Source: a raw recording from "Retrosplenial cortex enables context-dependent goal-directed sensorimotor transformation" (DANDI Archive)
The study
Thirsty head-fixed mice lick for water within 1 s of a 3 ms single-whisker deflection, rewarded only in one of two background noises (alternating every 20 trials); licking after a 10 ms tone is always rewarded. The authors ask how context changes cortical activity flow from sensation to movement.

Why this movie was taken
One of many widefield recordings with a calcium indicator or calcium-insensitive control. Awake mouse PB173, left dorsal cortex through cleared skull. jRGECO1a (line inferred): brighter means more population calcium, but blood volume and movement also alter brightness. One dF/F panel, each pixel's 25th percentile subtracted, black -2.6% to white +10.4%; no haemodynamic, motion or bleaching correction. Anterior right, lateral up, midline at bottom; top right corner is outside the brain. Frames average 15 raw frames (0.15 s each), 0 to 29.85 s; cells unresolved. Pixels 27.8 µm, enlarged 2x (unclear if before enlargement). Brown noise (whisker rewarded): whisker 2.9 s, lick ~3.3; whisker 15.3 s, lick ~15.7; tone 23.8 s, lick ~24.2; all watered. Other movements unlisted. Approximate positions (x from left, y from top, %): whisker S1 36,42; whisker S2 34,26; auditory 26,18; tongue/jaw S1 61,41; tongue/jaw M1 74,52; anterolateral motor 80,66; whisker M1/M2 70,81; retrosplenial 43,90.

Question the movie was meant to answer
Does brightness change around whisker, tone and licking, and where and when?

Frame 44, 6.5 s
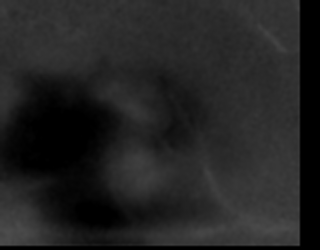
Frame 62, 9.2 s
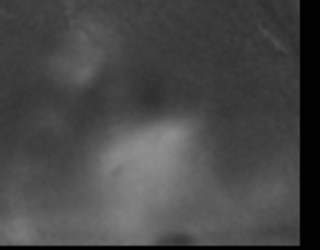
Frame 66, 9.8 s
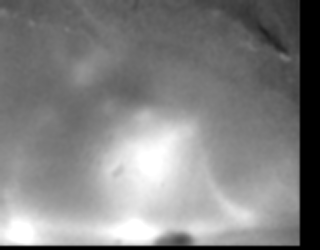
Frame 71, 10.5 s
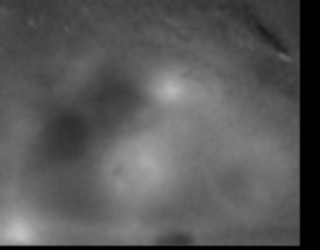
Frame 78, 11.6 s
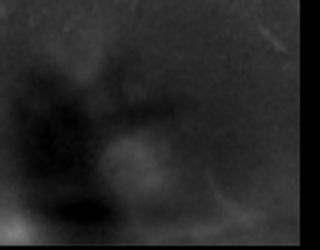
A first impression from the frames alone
Posterior pauses recur after movement bouts, with medial cortex darkening before visual cortex. Medial posterior cortex darkens about 0.15-0.3 s before a larger visual territory in frames 43-44, 77-78, 94-95 and 121-123, each time as limb or orofacial activity declines. At 6.5, 6.8 and 27.9 s part of the signal falls below the display minimum. Many of these lows come and go within 1-3 frames while the anterolateral mark stays steady and pale, which fits poorly with motion or slow blood volume. The repeated order at movement offset suggests a propagating down state or a drop in arousal starting near retrosplenial cortex (inference). The background does not mention this, and such dips would add variance to cue responses averaged over trials.

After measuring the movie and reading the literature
Fast brightness flicker in posterior mouse cortex
The back of the awake mouse's cortex flickers darker and brighter within fractions of a second while the animal appears still, probably from ordinary shared nerve-cell activity; the suggested pause that starts near the midline after each movement is not established.

The claim needs three things: downward events distinct from ordinary fluctuation, a link to movement offset, and a retrosplenial lead. The first two failed here and the third is weak. Movement video and raw 10 ms frames were not available, so bout offsets are read from anterior brightness.

Seen: posterior cortex in the main movie drops to the -2.6% display floor for one to three frames, in area-like outlines, and can rebound at once (frames 185-188: visual -1.9, +0.2, -2.6, +1.9%). Edge texture rises in bouts but not in most dips. Coinciding retrosplenial and visual dips exceed chance in 5 of 5 calcium movies from three mice at 0.5%, and in 4 of 5 at 1%, where PB176 fails. One tdTomato clip has none in 78 still frames, although it shows a light- or movement-like dip at frames 187-188. 

Against the interpretation: bright transients are about as common as dark ones (main retrosplenial 14 and 17; other movies mostly equal, PB174 retrosplenial 15 and 26), so 'pauses' describes half of a flicker. Low onsets within 1.5 s of a bout offset number 19 of 77, against 17.2 expected.

Order: at -1% retrosplenial cortex leads in 3 of the 4 named events and ties in the fourth. Jittering regions and thresholds keeps the lead in two, 94 and 121, and makes 43 a toss-up. In other movies eight post-offset events split 2 retrosplenial, 4 ties, 2 visual; by trough time 4, 2 and 2. All onsets split 11, 17 and 13, and frame changes correlate best at zero lag. A lead restricted to this movie is possible, but one frame is the sampling limit.

Processing: averaging to 0.15 s aliases any 3-5 Hz rhythm and hides short lags; clipping cuts troughs; the 25th-percentile baseline fixes what counts as low; a 30 s excerpt gives few bouts. None of these would create area-shaped transients, but they could shape order. Blood was uncorrected; one-frame reversals are too fast for it, slower lows are not.

Best account (inferred): ordinary quiet-wake fluctuations shared by retrosplenial and visual cortex. Nearest opened papers are awake ripple-linked deactivation, strongest and fastest in retrosplenial cortex (PMC9876570), and 5-Hz bouts in V1 and retrosplenial cortex with V1 leading (PMC12894671). These data cannot choose between them. In the passages read, the source paper reports evoked maps and zero-lag quiet-window correlations but not this. What remains is a real, familiar signal in a new recording.

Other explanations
1. A down state or arousal drop starting near RSC at movement offset: about 10%. For: 3 of 4 named main-movie events have RSC first at -1%; over 12 post-offset events in five movies RSC first 5, ties 5, visual first 2. Against: 5 against 2 is not distinguishable from chance (two-sided sign test p 0.45, inference from those counts); peaks equal dips; no excess after bouts.
2. Movement or stray light as main cause of the sharp dips: about 7%. For: tdTomato frames 90-112 and 187-188 change abruptly. Against: those are broad gradients with vessels and edges; most main dips have no edge change. The 78-79 event is less clean, since movement resumes by frame 81.
3. Blood volume: about 5% for one-frame dips, likelier for slow lows such as PB176 frames 105-112. Against: reversals of 2-4% in 0.15 s are too fast (established knowledge). Blood was not corrected.
4. Display or averaging: about 3% as sole cause. The 25th percentile sets the zero and makes small lows look black; clipping flattens troughs; neither creates transients.
5. A V1-leading 5-Hz rhythm as the source of RSC-first onsets: simulation gave 0.2-0.3% RSC first, but only for one waveform with equal amplitudes, so it does not exclude oscillations in general.

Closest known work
PMC9876570 (opened, passages), nearest for the dark patch: awake voltage imaging; after hippocampal ripples in still mice the neocortex deactivates, agranular RSC strongest and fastest. Same: stillness, posterior-medial focus, RSC early. Differs: voltage, ripple-aligned averages, no licking task.
PMC12894671 (opened, passages), nearest for the two-area flicker: 5-Hz bouts in V1 co-occurring in RSC, depolarization then hyperpolarization, lag about 18 ms with V1 leading. Same: territories and alternation. Differs: voltage, visual stimuli and a psychedelic, opposite lead.
PMC7096182 (opened, passages): medial-to-lateral activation around ripples. Differs: activation, sleep/anaesthesia.
PMC5883328 (opened, passages): arousal depolarizes then hyperpolarizes V1. Differs: locked to arousal and running, not fast dips.
PMC11116703 (not opened, search text): RSC in ICA under anaesthesia.
Left as new: only that it is visible in red calcium signals between trials of this task.

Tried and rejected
Repeated or frozen frames: none (minimum mean frame difference 0.154). Special downward 'pauses': rejected, peaks match dips. Enrichment after bouts: not found. General RSC lead: not found across all onsets; a weak tilt after bouts remains (5 RSC, 5 ties, 2 visual of 12). V1-leading 5-Hz bursts as the source of RSC-first order: unlikely in one simulated waveform. Not run, for lack of data: raw 10 ms lags, video-defined offsets, reflectance correction, electrodes, pupil.

